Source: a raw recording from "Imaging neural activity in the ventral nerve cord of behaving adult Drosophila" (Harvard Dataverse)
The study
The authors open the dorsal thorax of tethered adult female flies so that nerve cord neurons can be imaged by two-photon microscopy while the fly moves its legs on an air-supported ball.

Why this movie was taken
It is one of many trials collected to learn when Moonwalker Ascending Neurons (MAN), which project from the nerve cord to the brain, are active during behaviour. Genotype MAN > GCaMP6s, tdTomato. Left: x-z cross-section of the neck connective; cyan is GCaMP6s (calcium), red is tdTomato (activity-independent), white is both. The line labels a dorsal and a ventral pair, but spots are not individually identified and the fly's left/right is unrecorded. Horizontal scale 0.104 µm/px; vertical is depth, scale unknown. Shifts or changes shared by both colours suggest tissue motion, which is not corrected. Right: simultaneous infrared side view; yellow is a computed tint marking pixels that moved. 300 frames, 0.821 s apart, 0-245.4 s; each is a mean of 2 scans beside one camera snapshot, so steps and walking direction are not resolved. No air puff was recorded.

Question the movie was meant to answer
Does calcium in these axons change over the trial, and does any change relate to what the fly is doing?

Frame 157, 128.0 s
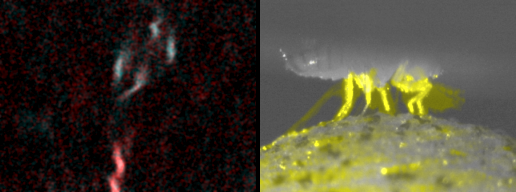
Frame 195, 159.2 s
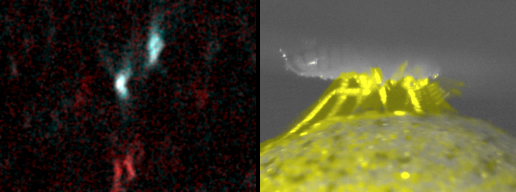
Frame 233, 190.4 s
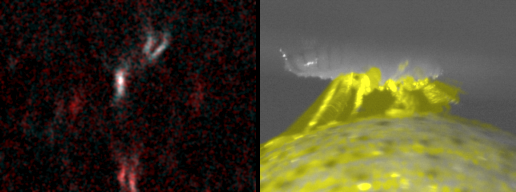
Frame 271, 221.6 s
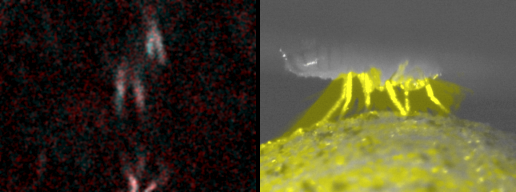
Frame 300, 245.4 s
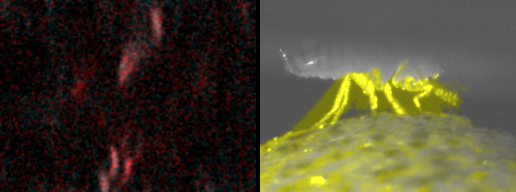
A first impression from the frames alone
Deep axon calcium rises on its own schedule, once at the shallow pair's lowest point. GCaMP6s in the deep structure rose against tdTomato at 187-188 s with the shallow pair near its floor, rose strongly from 215 to 220 s, and later fell while the shallow pair climbed to its trial peak. tdTomato barely changed during the main rise, so shared motion or light leaking from the shallow axons is unlikely. The slow five-second rise contrasts with the two-frame onset of the shallow pair and suggests a different input or role.

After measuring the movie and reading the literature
Deep nerve fibre partly follows its own schedule
In a fly imaged as it moved, a deep nerve fibre, possibly the less-studied ventral kind of moonwalker ascending neuron, brightened at times when the shallow pair did not, and in one trial of a second fly a similar deep spot brightened at 10 of 15 movement starts, 6 of them without the shallow pair.

Two things could not be tested: which neuron the deep spot is, and what drives it. A link to movement found no support in the main movie. What is seen is narrower: a deep labelled spot in the neck connective whose calcium is partly out of step with the shallow moonwalker pair, in 2 of 2 flies where it could be measured.

I located each structure from tdTomato alone and measured GCaMP6s against it. At 187.1 s the deep ratio jumped from 0.16 to 0.53 in one frame while the shallow pair sat near its floor; the shallow pair climbed about 2 s later. From 215.0 to 219.9 s the deep ratio rose from 0.12 to 0.80 although the shallow pair was already high. After 229.8 s the deep signal fell while the shallow pair reached its trial maximum. Of 7 deep rises, the shallow pair did not rise in 5. Red was mostly steady, green matched the red spot, and surroundings hardly changed. Two-scan averaging causes split spots and dropouts such as frame 276, but affects both colours. The signals are still coupled (r 0.45).

The first reader's kinetic argument fails, because the 187 s rise took one frame. A deep high state at 0-20 s was also missed.

In one trial of a second fly, a similar spot rose at 10 of 15 movement starts, against 4.2 expected by chance; the shallow spots rose at 5 and 4, and deep rose alone at 6. Movement predicted what remained of the deep signal after removing the shallow one (r 0.41), and deep red did not follow movement. Against this, the shallow pair also followed movement, deep's advantage in correlation was not significant (p 0.08 and 0.13), all three spots fell at most stops, and the averaged start step was borderline (p 0.054). In the main movie movement did not predict the deep signal, but that fly rarely stops. A third fly could not be measured cleanly.

The source paper, the nearest I opened, labels the ventral pair but analyses only the dorsal pair, because it 'showed conspicuous changes'. A later screen used the same line and reports MANs encoding pushing, backward walking and, weakly, forward walking; the passages read do not separate dorsal from ventral. Left as new is activity in a deep labelled spot, perhaps ventral MAN, out of step with the shallow pair. Quantifying it across all deposited MAN trials with ball velocities, and in a ventral-only driver, would decide what it is and what it reports.

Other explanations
- Light from the shallow axons or scattered neuropil: about 3%. Deep rises at the shallow floor and is lowest while shallow is high; ring and background barely change.
- Tissue motion, focal shift or the processing: about 7% as full explanation. Each frame averages 2 scans, which splits and blurs spots and can make single-frame dropouts (frame 276), but acts on both colours. Clipping at the lower field edge, smoothing and 8-bit gamma also act on red. They could not give multi-frame green-only changes with steady red and near-zero green-red offset. Plane shifts do occur: fly2 deep red jumps to about 280 at 206-214 s; leaving 204-217 s out keeps the ball correlation at 0.57. The contrast limits are fixed, but G/R is in display units.
- A different labelled axon, not ventral MAN: about 40%. Only one deep spot is resolved, off the dMAN midline and near the lower edge; the record warns that spots may include other axons.
- Same drive as dMAN with a different threshold or indicator nonlinearity: about 10%. One shared drive would not give deep low with shallow high at 215 s and the reverse at 187 s. A shared part of the drive is likely.
- Slow kinetics as the mark of a different input: disfavoured (one-frame onset at 187 s; short-lag autocorrelation 0.86 vs 0.89 and 0.72 vs 0.75).
- Proboscis, abdomen or grooming trigger: cannot tell. Side views show no distinct act at these times, with one snapshot per 0.8 s.

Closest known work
Nearest: PMC6197219 (opened, passages): same line and dataset; dMAN synchrony and pushing events. Same: my shallow pair r 0.96. Differs: the ventral pair is labelled but not analysed. Left as new: calcium changes in a deep labelled spot, out of step with the shallow pair in 2 flies.
PMC10076225 (opened, passages): screen of 247 ascending-neuron ROIs including the same MAN-spGal4 line. Reports MANs encoding pushing and backward walking with weaker forward walking, and that ascending neurons most often encode walking. Same: an ascending axon following locomotion is ordinary. Differs: passages read do not separate dorsal from ventral MANs; its per-line supplementary traces might show further MAN ROIs and were not available.
PMC11446846 (opened, passages): halting circuits including ascending brake neurons; different cell types.
Bidaye et al. 2014 Science (not opened): the source paper says MAN activation, together with MDN, gave more sustained backward walking.

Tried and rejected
- Slow onset as a signature of different input: rejected, since the 187 s rise took one frame.
- Deep reliably leading shallow in the main movie: rejected; at the other six shallow onsets deep moved little.
- Main-movie deep against ball, hind, middle, front, head or wing-area motion: no useful prediction. The same ball measure predicts deep in fly2 (R2 0.35, against 0.14 for shallow), so the method can find a case.
- Ball-blur speed proxy: no relation at frame level and weakly negative after filtering (r -0.25 with deep); its fly2 check returned nan, so it carries no weight.
- Stronger ball correlation for deep than shallow in fly2: not significant (p 0.08, 0.13).
- Decay at stops as specific to deep: rejected. The average stop step was also not significant.
- Box ratios in the two fly1 trials: spots overlap and low red gives unstable ratios; not used.

